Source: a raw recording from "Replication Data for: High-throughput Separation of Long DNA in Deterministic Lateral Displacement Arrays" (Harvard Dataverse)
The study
The authors pump stained, purified DNA through PDMS micropillar arrays (deterministic lateral displacement, designed to shift objects above a threshold size sideways) and record where DNA of different lengths travels at different pressures and concentrations. There are no cells; motion is passive.

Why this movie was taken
It belongs to a series mimicking long DNA in a background of short fragments. Phage lambda DNA (48.5 kbp; 3.7 µg/mL here, higher in other movies) is mixed with a 0.25-10 kbp ladder (100 µg/mL) and filmed at several pressures. This is the outlet region at 500 mbar, about 4.2 mm/s mean speed in the gaps. Two panels show the same region simultaneously through a colour splitter: left lambda (YOYO-1), right ladder (YOYO-3). Sides, dyes and right-to-left flow are inferred; panels are not registered and bleed-through is uncorrected. Pillars are unstained, pitch about 18 µm. Widefield, 10x, 1.6 µm/pixel; 220 raw frames, 51.7 ms apart (50 ms exposure), from 24.32 to 35.65 s of a 60 s recording. Flow onset is unknown; moving DNA is motion-blurred and apparent motion may be aliased. Contrast is fixed separately per panel, so brightness cannot be compared between them.

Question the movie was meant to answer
Where across the array width do the lambda and ladder DNA leave at this pressure, and how do their distributions compare?

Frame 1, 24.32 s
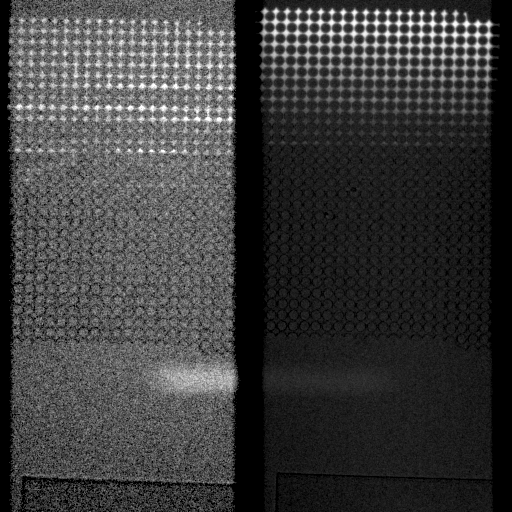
The system is a passive sorter in which pressure drives stained DNA past tilted rows of PDMS pillars. Coils that behave as small follow the streamlines and zigzag between lanes, whereas those above a critical effective size are bumped along the pillar tilt. DNA is soft, so that size depends on length and on how shear stretches or orients the coil; at high concentration, neighbouring coils may also interact. The experiment asks whether 48.5 kbp lambda still leaves in a different place from an excess of ladder fragments at 500 mbar.

DNA already occupies the outlet. The ladder fills the lanes densely near one edge of the array and fades over about a dozen lanes, as expected for many fragments averaged together. Lambda signal also occupies those lanes, but stays nearly as strong to about lane ten, with brighter trains in lanes seven, nine and ten and short runs in lane thirteen, where ladder is nearly gone. Fluid slows in the wide pools between the 2.8 µm gaps, so 4.2 mm/s in the gaps implies a mean advance of only about 1.5 mm/s, or four pitches per exposure. The longer runs are therefore trains or clusters; at 3.7 µg/mL each pool should hold many coils, so single coils probably form the smooth background. Some lambda-panel signal near the edge could be ladder bleed-through, and one frame cannot establish lambda's average exit position.

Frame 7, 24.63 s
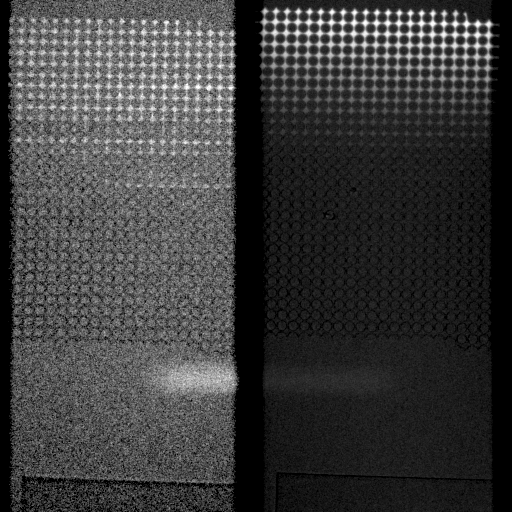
Lambda DNA passes the outlet as irregular trains on top of a steady background, while the ladder leaves as a near-steady stream. The strongest lambda lanes at 24.32 s lose their intensity over the next 0.1-0.2 s as their trains drain downstream, and other lanes carry the signal instead. In the innermost lit lane, thirteen, a second run follows the first and advances about six pitches between 24.48 and 24.53 s, roughly 2 mm/s. At that rate DNA needs nearly 0.2 s to cross the view, so the lane's changing pattern is successive passages at ordinary speed.

At 24.58 s a faint signal appears at the upstream edge, and by 24.63 s it streaks along about ten pitches, three lanes beyond the earlier inner limit; by 24.68 s it fills the downstream half. It moves at roughly 3 mm/s, faster than the trains, and confirms the inferred flow direction. It is probably a lambda coil or small cluster in the fast mid-channel fluid, displaced further than most, though chance entry position could contribute. The main ladder profile does not visibly change, which argues against a flow disturbance shared by both DNAs.

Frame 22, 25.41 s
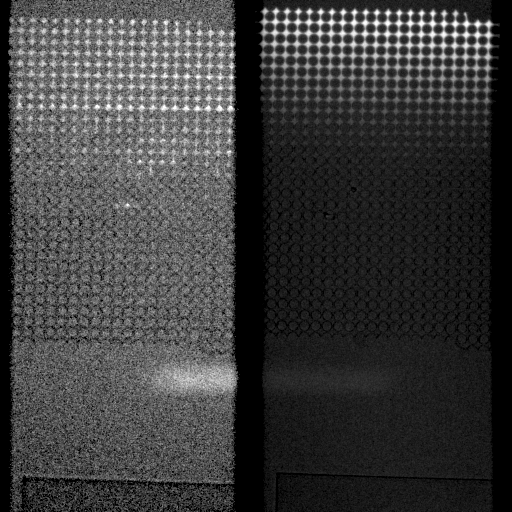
Lambda DNA keeps leaving in bursts, and one slow object confirms the flow direction. By 25.15 s it has appeared at the upstream edge with no obvious ladder counterpart, and by 25.41 s it has moved about nine pitches downstream along a single lane, some four lanes beyond the main lambda fringe. That is roughly 0.6 mm/s, about a third of the 2 mm/s at which the lambda trains advance. Its blur spans only one or two pitches, so aliasing is unlikely. It probably travels in slow fluid near the floor, ceiling or pillars, or repeatedly touches surfaces; it could be a lambda coil, a clump or stained debris. Slow passage concentrates its light, so its brightness does not by itself mean more DNA.

Elsewhere, lambda lanes brighten and fade. Lane nine lights first upstream at 25.25 s, then across the whole view at 25.41 s, as expected for a train entering at the usual speed and still being fed. A shorter run in lane fourteen follows from 25.30 s at about 1 mm/s. The main ladder profile stays steady, so the bursts reflect uneven lambda supply, probably clusters or local surpluses of coils, and not changing flow.

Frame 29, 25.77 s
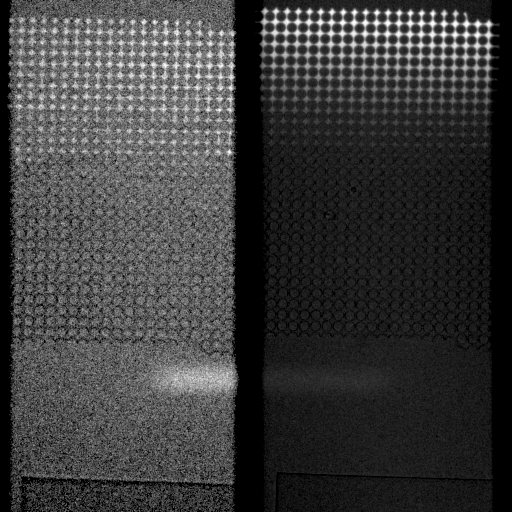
Lambda DNA shifts from a few strong streams to a weaker, more even spread, because several dense trains leave and only the steadier background remains. The bright lane nine empties from its upstream end first, leaving only its downstream part lit at 25.56 s, so a finite train of DNA has passed. Lane thirteen lights upstream at 25.46 s and is lit farther downstream by 25.56 s.

The slow object makes one clear step toward the ladder-rich edge. It nearly stalls between 25.46 and 25.51 s while sliding sideways around a pillar, enters the next lane outward by 25.56 s, then streaks along that lane at roughly 1.4 mm/s at 25.61 s and leaves. This is the zigzag step expected of something that is not bumped at every pillar, perhaps with brief surface contact; its speeding up suggests that it had been held in slow fluid beside the pillar.

The main ladder profile stays steady. Counted from the array edge, lambda now fades after about thirteen lanes, just beyond the faint limit of ladder signal, so the two distributions overlap extensively even though lambda is weighted further inward.

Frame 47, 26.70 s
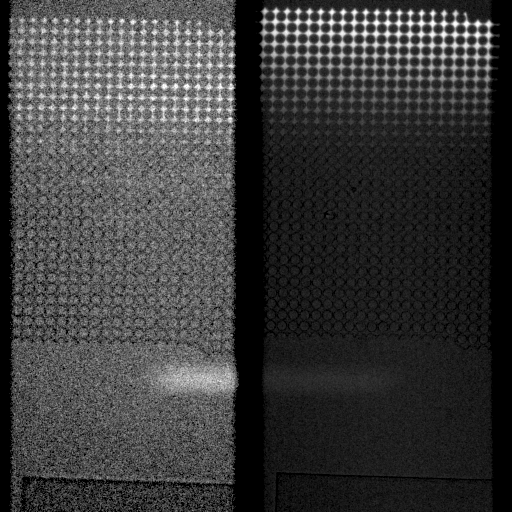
Lambda DNA gathers again into strong, intermittent streams, so the weaker, more even spread at 25.77 s was a temporary lull. About ten lanes in from the array edge, one lane lights along its upstream half at 26.08 s, then mainly in its middle and downstream part at 26.23 s. Fresh DNA then enters its upstream side at 26.39 s and reaches its middle by 26.54 s. Each displacement fits trains advancing at about 2 mm/s, and the upstream return shows that a second group follows the first along the same path, as similar entry positions or interactions upstream might produce.

Beyond this lane lambda thins by 26.70 s, leaving most of its strong signal in roughly lanes six to ten. Farther in, one compact object travels along lane seventeen, from near the upstream edge at 26.18 s to beyond mid-view by 26.34-26.39 s. It moves at about 0.9 mm/s, half the speed of the trains, and keeps its lane; it is probably a displaced lambda coil or clump in slow fluid, though debris is possible.

The ladder still peaks nearest the edge and barely changes. Lambda therefore remains weighted inward within an overlapping distribution, with its apparent inner limit shifting as trains pass.

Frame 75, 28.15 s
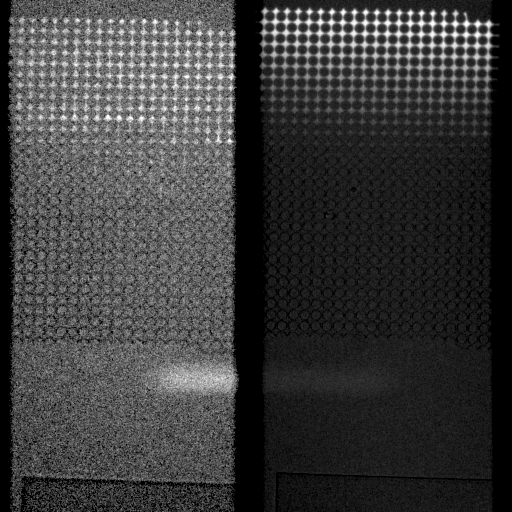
Lambda DNA repeatedly uses the same path near the inner edge of its main stream, about ten lanes in, so this is a favoured exit route and not a single passing clump. At 27.17 s a train fills the upstream half of that lane while the next lane toward the ladder-rich edge is stronger farther downstream. That could suggest a zigzag step, but the tenth-lane train then runs straight on to the downstream end by 27.27-27.32 s, while the ninth-lane signal drains away ahead of it. The two lanes therefore carry different DNA. The tenth lane brightens again upstream at 27.68 and 27.89 s; by 28.15 s its strongest signal lies farther downstream.

A minority travels farther inward: faint signal broadens the fringe at 27.42 and 27.68 s, and at 28.15 s a short run enters two lanes beyond the favoured one. Some eight lanes beyond it, a compact object enters at 27.27 s, advances at about 1 mm/s, then halts at a pillar from 27.42 to 27.53 s. It gains only one further pitch, sliding sideways, before it is lost after 27.63 s. It is probably a lambda coil, clump or debris held by surface contact. The main ladder profile stays steady, so lambda still overlaps it while remaining weighted inward.

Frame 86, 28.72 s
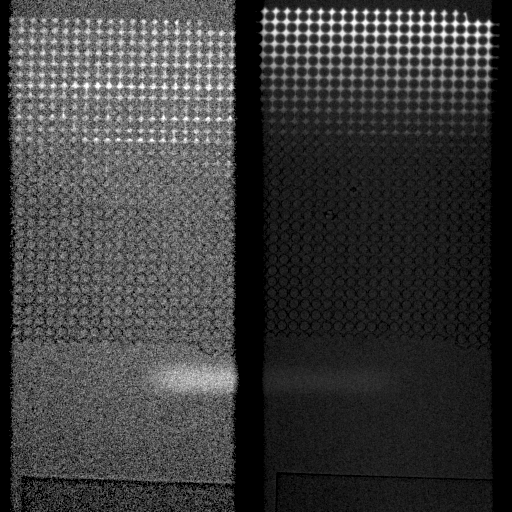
Lambda DNA now uses several preferred paths at once, and the lane about twelve in from the array edge carries a long succession of trains. That lane, entered by only a short run at 28.15 s, is lit for at least half its length in most later frames. This lasts about 0.5 s, well over the 0.2 s that a train needs to cross the view, so successive groups must be feeding it. Shorter trains pass nearer the edge: the ninth lane lights upstream at 28.25 s and keeps only its downstream end by 28.51 s, and the seventh begins similarly at 28.61 s.

One faint object travels about five lanes beyond the fringe. Its traces at 28.46 and 28.51 s nearly join end to end along one lane, giving roughly 3 mm/s, faster than the trains. It is probably a strongly displaced lambda coil or small cluster in fast mid-channel fluid, so far-displaced DNA is not always slow. It has no visible ladder counterpart.

The main ladder profile holds steady, so the changing lanes reflect lambda's irregular supply, not shifting flow.

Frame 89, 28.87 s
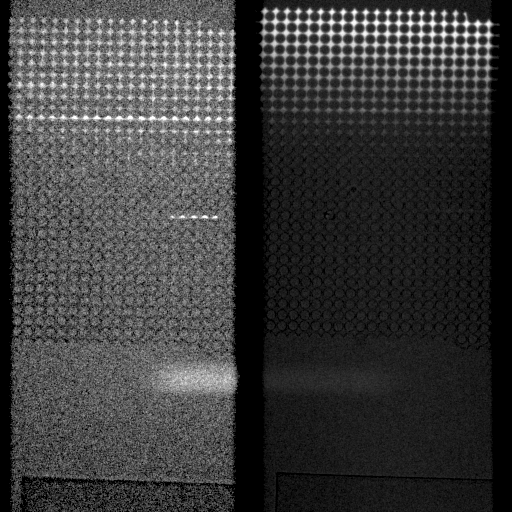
Lambda's strongest exit stream shifts back outward by about two lanes as one train of DNA leaves and a stronger one arrives. The stream about twelve lanes in drains from its upstream end, keeping mainly its downstream half at 28.77 s and almost nothing by 28.82 s. Meanwhile DNA enters the tenth lane, lighting a few upstream pools, then about half the view, then all of it by 28.87 s. This front crosses over about three frames, roughly 2 mm/s. That is the usual advance through the array, where fluid spends most of its time in the wide pools between gaps, and more lambda follows closely on this recurring path.

A compact object enters about nine lanes farther inward at 28.82 s, then traces five pitches by 28.87 s, roughly 1.6 mm/s, only a little slower than the trains. Its displacement suggests a lambda clump or strongly bumped coil, though chance entry position or debris remains possible. Its ladder-panel counterpart is very faint and could be bleed-through. The main ladder profile stays steady.

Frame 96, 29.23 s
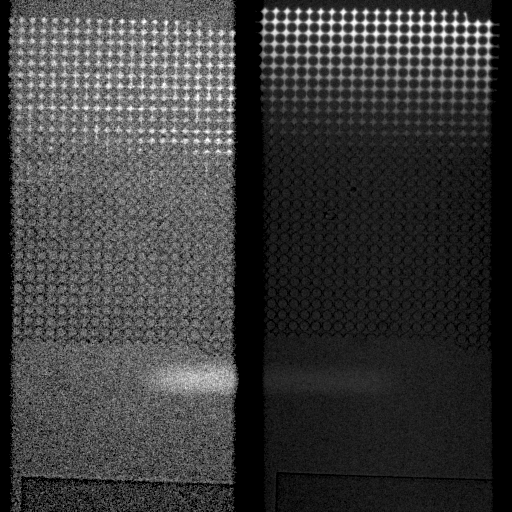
The displaced object is briefly caught by a pillar, then carried on in the same lane, so it resists stepping back toward the ladder-rich edge. It advances about five pitches per frame (roughly 1.7 mm/s) until 28.98 s, when its leading end turns sideways by about half a lane. By 29.08 s it has gained only about a pitch and its trace bends back into the lane; at 29.13 s it streaks on near its former speed, then leaves. Drag probably freed a coil or clump snagged on the pillar, or returned it after an attempted zigzag step; the images cannot tell which, and debris remains possible.

Meanwhile the tenth-lane train drains from upstream and is gone by 29.08 s. Lambda then spreads across several lanes, with signal also between lanes, suggesting crossings or slow DNA behind pillars. By 29.23 s new DNA enters roughly lanes eleven to thirteen, with the innermost run shortest, moving lambda's exit inward again. The ladder's main profile holds steady.

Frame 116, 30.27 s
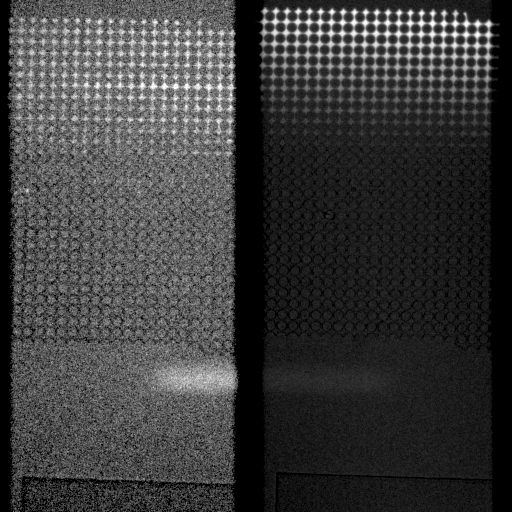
Lambda's inner trains clear out, and its strongest signal moves outward again while the outer reach of the distribution hardly changes. The DNA that entered lanes eleven to thirteen is reduced by 29.39 s to a bright downstream half of lane twelve, then is largely gone by 29.60 s, when lambda is spread more evenly. Weak fresh DNA enters lane thirteen at 29.91 s and reaches its downstream half by 30.11 s. Lane eight lights across the view at 30.01 s and has drained to its downstream end by 30.11 s; by 30.27 s lane seven dominates. Lambda therefore probably has a broad range of paths, sampled unevenly by passing trains.

A compact object enters lane nineteen at 29.85 s and keeps that lane for about twelve pitches to 30.11 s, at about 0.8 mm/s. By 30.21 s it has gained only about a pitch and shifted half a lane sideways, as if held at a pillar. Like the object near 29.0 s, it is probably a displaced lambda coil or clump meeting a pillar, with debris still possible. The spot in lane seventeen at 30.27 s is separate, having sat there since 30.21 s. The main ladder profile is unchanged.

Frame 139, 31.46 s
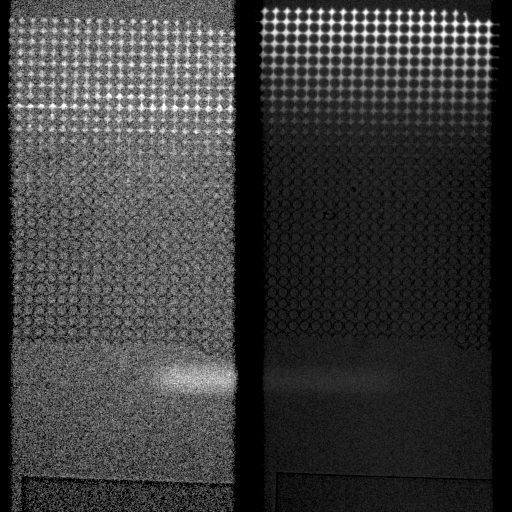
Lambda DNA moves back inward from lane seven, so the outward shift at 30.27 s was another temporary swing in an unevenly supplied distribution. Lanes eight to ten brighten upstream at 30.48 s, while lane seven stays strong or is refilled until about 31.05 s, far longer than a single crossing. Lane twelve is lit mainly upstream at 30.68 s, then downstream at 30.84 s. That delay of about three frames fits one train carried across at the usual 2 mm/s. Lane twelve then fades. Lane nine brightens upstream at 31.05 s, then carries DNA across the view at 31.25 and, most strongly, 31.46 s, with a second stream in lane eleven. This is probably a succession of dense groups sharing similar paths, though hydrodynamic or coil-coil interactions upstream could also bunch them.

A faint run about sixteen lanes in at 30.68-30.73 s, with no visible ladder counterpart, is probably another rare, strongly displaced lambda coil or cluster, moving faster than the trains. The ladder still peaks at the edge and holds steady, so lambda remains weighted inward but not fully separated from it.

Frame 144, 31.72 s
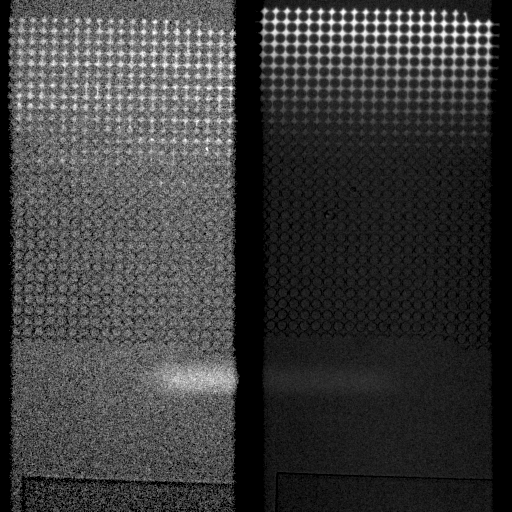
Lambda DNA swings inward once more: the dense train in lane nine runs out and new DNA enters about three lanes farther in. Lane nine weakens at 31.51 s, refills by 31.56 s, then keeps mainly its downstream half at 31.61 s and fades, so at least two closely spaced groups probably made up that train. By 31.72 s lane twelve is lit along roughly its upstream half, with fainter DNA in lane thirteen.

One object enters lane fourteen at 31.56 s and advances four to five pitches per frame, about 1.6 mm/s, fading by 31.72 s. It holds its lane without a visible sideways step and moves almost as fast as the denser trains, so it is probably a displaced lambda coil or small cluster carried in ordinary flow. A still fainter trace near lane sixteen may be another. The main ladder profile is unchanged, so lambda's inward tail again reflects uneven supply and not altered flow.

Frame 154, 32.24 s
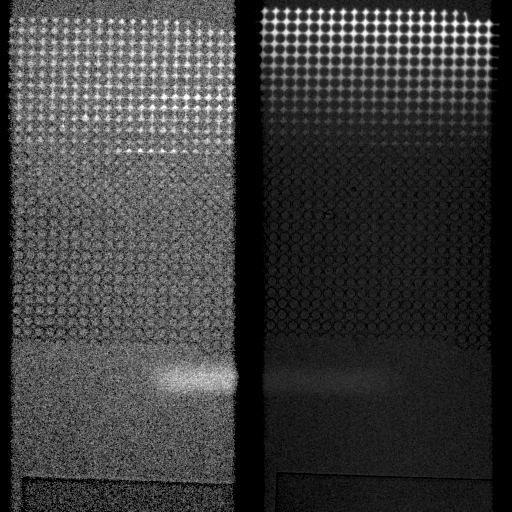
Lambda DNA leaves in a rapid series of separate trains, each about a lane nearer the array edge than the last, before one displaced passage pushes its limit inward again. The DNA entering lane twelve at 31.72 s lights most of that lane by 31.82 s. Lane eleven is then fed from upstream, and by 31.98 s only its middle remains bright. Lane ten takes over upstream at 32.08 s, and lanes eight and nine at 32.24 s. Because each lane lights from its upstream side, these are probably different molecules, not one train zigzagging outward within view; chance arrivals could equally produce the order.

In lane thirteen, signal enters at 32.13 s and by 32.24 s is a bright run of about six pools with emptied ones behind it. If this is one object, it moves at roughly 1.5-2 mm/s, the usual rate for lambda trains here, and holds its lane, so it is probably a displaced lambda cluster or short train. Any ladder counterpart is very faint and may be bleed-through. The main ladder profile stays steady.

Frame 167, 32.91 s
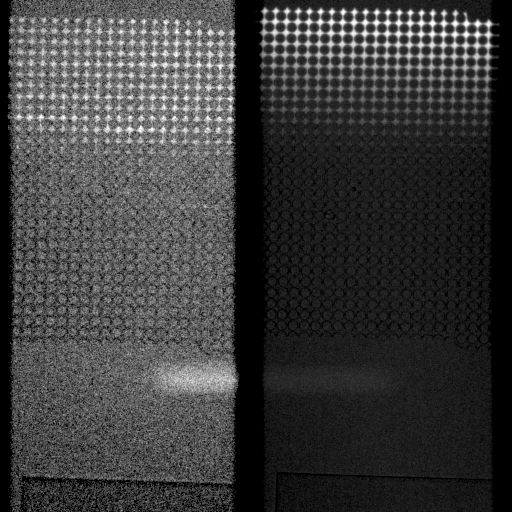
Lambda DNA keeps arriving in separate trains, and several of them now stay in their lanes as they leave. The trains entering lanes eight and nine pass to the downstream half by 32.34 s, supporting the earlier reading that adjacent lanes carry different molecules. A faint remnant at the downstream end of lane thirteen fits its bright run leaving at about 2 mm/s.

Lane twelve fills from upstream at 32.34 s, carries signal along most of its length at 32.60 s and is largely empty by 32.70 s, so successive groups probably fed it. A compact spot in lane thirteen advances only about two pitches between 32.60 and 32.70 s, probably a coil or clump slowed near a surface; debris is possible.

Fresh lambda lights lanes ten and eleven upstream at 32.80 s. By 32.91 s lane ten is brightest downstream and lane eleven mid-view, so lane eleven's DNA is either slower or being replenished. The ladder profile is unchanged, consistent with irregular lambda supply in steady flow.

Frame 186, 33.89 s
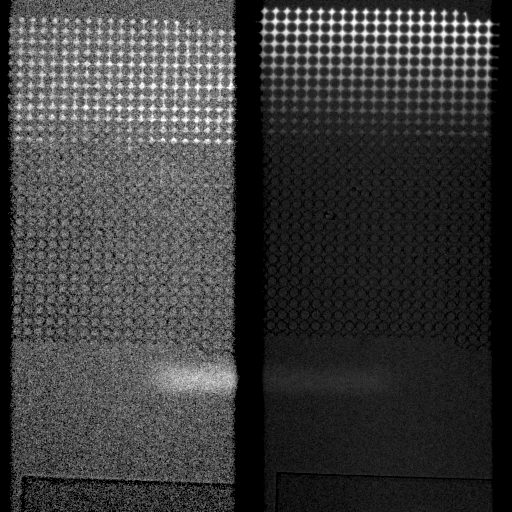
Lambda DNA's main stream swings outward and then inward again, while two slow objects follow the same path far beyond it. The lane-ten train keeps only its downstream half at 33.06 s, then clears. Fresh DNA favours lanes nine and ten upstream by 33.43 s, lane eleven at 33.58 s and lane twelve at 33.74 s. That first lane-twelve run crosses and leaves within about 0.15 s, and a second run enters the upstream part of the same lane at 33.89 s, so separate groups share this path.

About seventeen lanes in, one object crosses almost the whole view from 33.06 to 33.42 s, and another enters the same lane just as the first leaves. They advance at roughly 0.8 and 1 mm/s, about half the speed of the trains. Neither steps back toward the edge; with a row shift of 1/50, a coil following the streamlines would also often cross these twenty pitches without stepping, so this fits bumping but does not prove it. Both are probably displaced lambda coils or clumps in slow fluid, perhaps sharing an entry path; coincidence and debris remain possible. The main ladder profile is unchanged.

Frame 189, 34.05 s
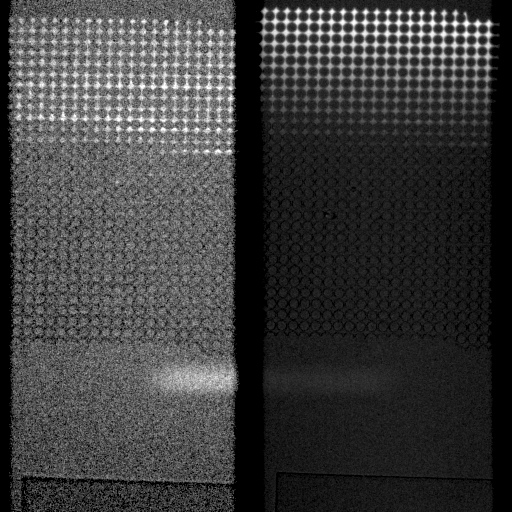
Lambda DNA's inner fringe now resolves into individual passages, and one can be followed across the whole view. In lane twelve, a run of about seven pools enters upstream at 33.89 s, occupies the middle at 33.94 s and reaches the downstream end by 33.99 s. The three traces nearly join end to end, each about as long as the step between frames, as expected for one compact object blurred by its motion. This is probably a tight cluster, or an unusually bright coil, moving at about 2.5 mm/s, somewhat faster than most lambda trains, without a zigzag step in view. It is therefore carried freely near mid-channel and is not held back by the pillars.

Lane ten drains to its downstream half while DNA enters lane eleven, its front advancing at a similar rate. At 34.05 s a short run enters lane thirteen, so lambda's inner limit moves inward by one more lane through a new arrival, not sideways movement of the lane-twelve object. The main ladder profile is unchanged, again pointing to irregular lambda supply in steady flow.

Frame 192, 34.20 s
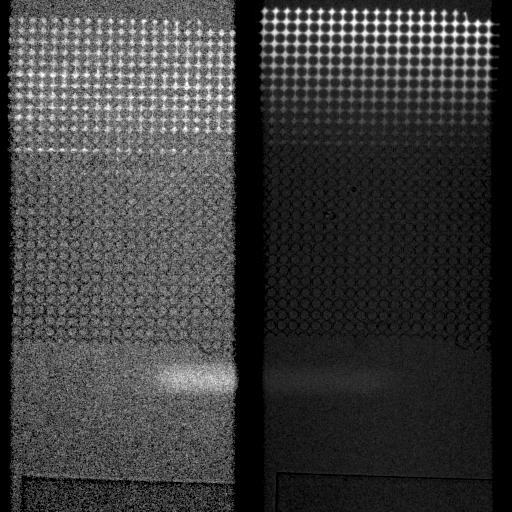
A displaced group of lambda DNA crosses the view in lane thirteen without stepping back toward the array edge. Bumped coils would do this, but at a row shift of 1/50 many zigzagging coils would also cross twenty pitches without a step. The short run that entered at 34.05 s reaches about mid-view by 34.10 s; its bright part passes through the middle at 34.15 s and occupies the downstream half by 34.20 s. That is six to eight pitches per frame, roughly 2-2.7 mm/s, close to the earlier lane-twelve object. At 34.10 s, however, the run spans about ten pools, longer than one step, and a fainter stretch follows it later, so probably at least two clusters share this path. Lane twelve stays dim throughout, so no appreciable exchange with it is visible.

Meanwhile the trains in lanes ten and eleven drain downstream and leave, with weaker DNA replacing them. A new train runs along lane six, brightest at its downstream end by 34.20 s, with more signal in lanes seven to nine, so most lambda now leaves nearer the edge than the lane-thirteen group. The main ladder profile is unchanged, so its inner tail still overlaps that stream.

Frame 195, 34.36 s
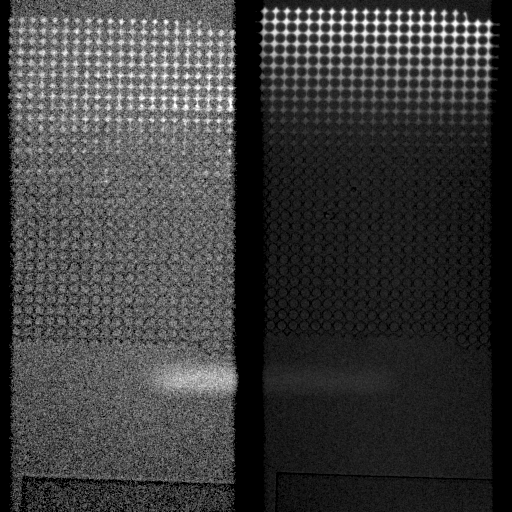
Lambda's main stream draws back toward the array edge as the displaced group leaves, while a few coils or clumps still travel farther inward. The bright lane-thirteen run is almost gone by 34.25 s, as expected at its earlier speed. Weaker signal then spreads along lanes twelve and thirteen at 34.30 s and thins again, so only sparse DNA follows.

Fresh lambda enters the upstream end of lane nine from 34.25 s and is still entering there at 34.36 s. DNA leaves that part of the view within about one frame, so a continuing supply must be replenishing it; lanes six to eight also brighten upstream by 34.36 s. Signal also links neighbouring lanes, consistent with zigzag crossings or DNA lingering beside pillars.

A compact object enters lane fifteen at 34.30 s and advances about two pitches by 34.36 s, under 1 mm/s. Another spot spans lanes fifteen and sixteen farther downstream at 34.36 s, as something passing between pillars would, but cannot be linked securely to earlier ones. Both are probably slow lambda coils or clumps; debris remains possible. None has a clear ladder counterpart, and the main ladder profile is unchanged.

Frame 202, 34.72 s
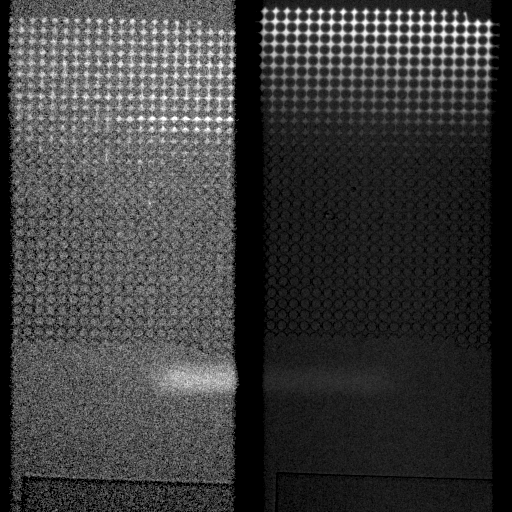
Lambda DNA clears from lanes eight and nine, then a dense new pulse enters lanes ten and eleven, moving the main exit stream inward again. Lane eight is lit across the view at 34.46 s, but by 34.56 s mainly the downstream parts of both lanes remain bright. Lane ten lights upstream at 34.62 s and lane eleven strengthens beside it. By 34.72 s they carry bright runs of about eleven and eight pools. The leading DNA gains roughly four to six pitches in the last frame step, about 1.5-2 mm/s, the usual rate for lambda trains. The near-simultaneous arrival suggests a group of coils split between adjacent paths, though chance could produce it.

In lane fourteen, a displaced object advances three to four pitches between 34.62 and 34.67 s, roughly 1.2 mm/s. A short sideways trace toward lane thirteen at 34.72 s, a little farther downstream, may be this coil or clump meeting a pillar or starting a zigzag step. The main ladder profile is unchanged, so the pulse again reflects uneven lambda supply.

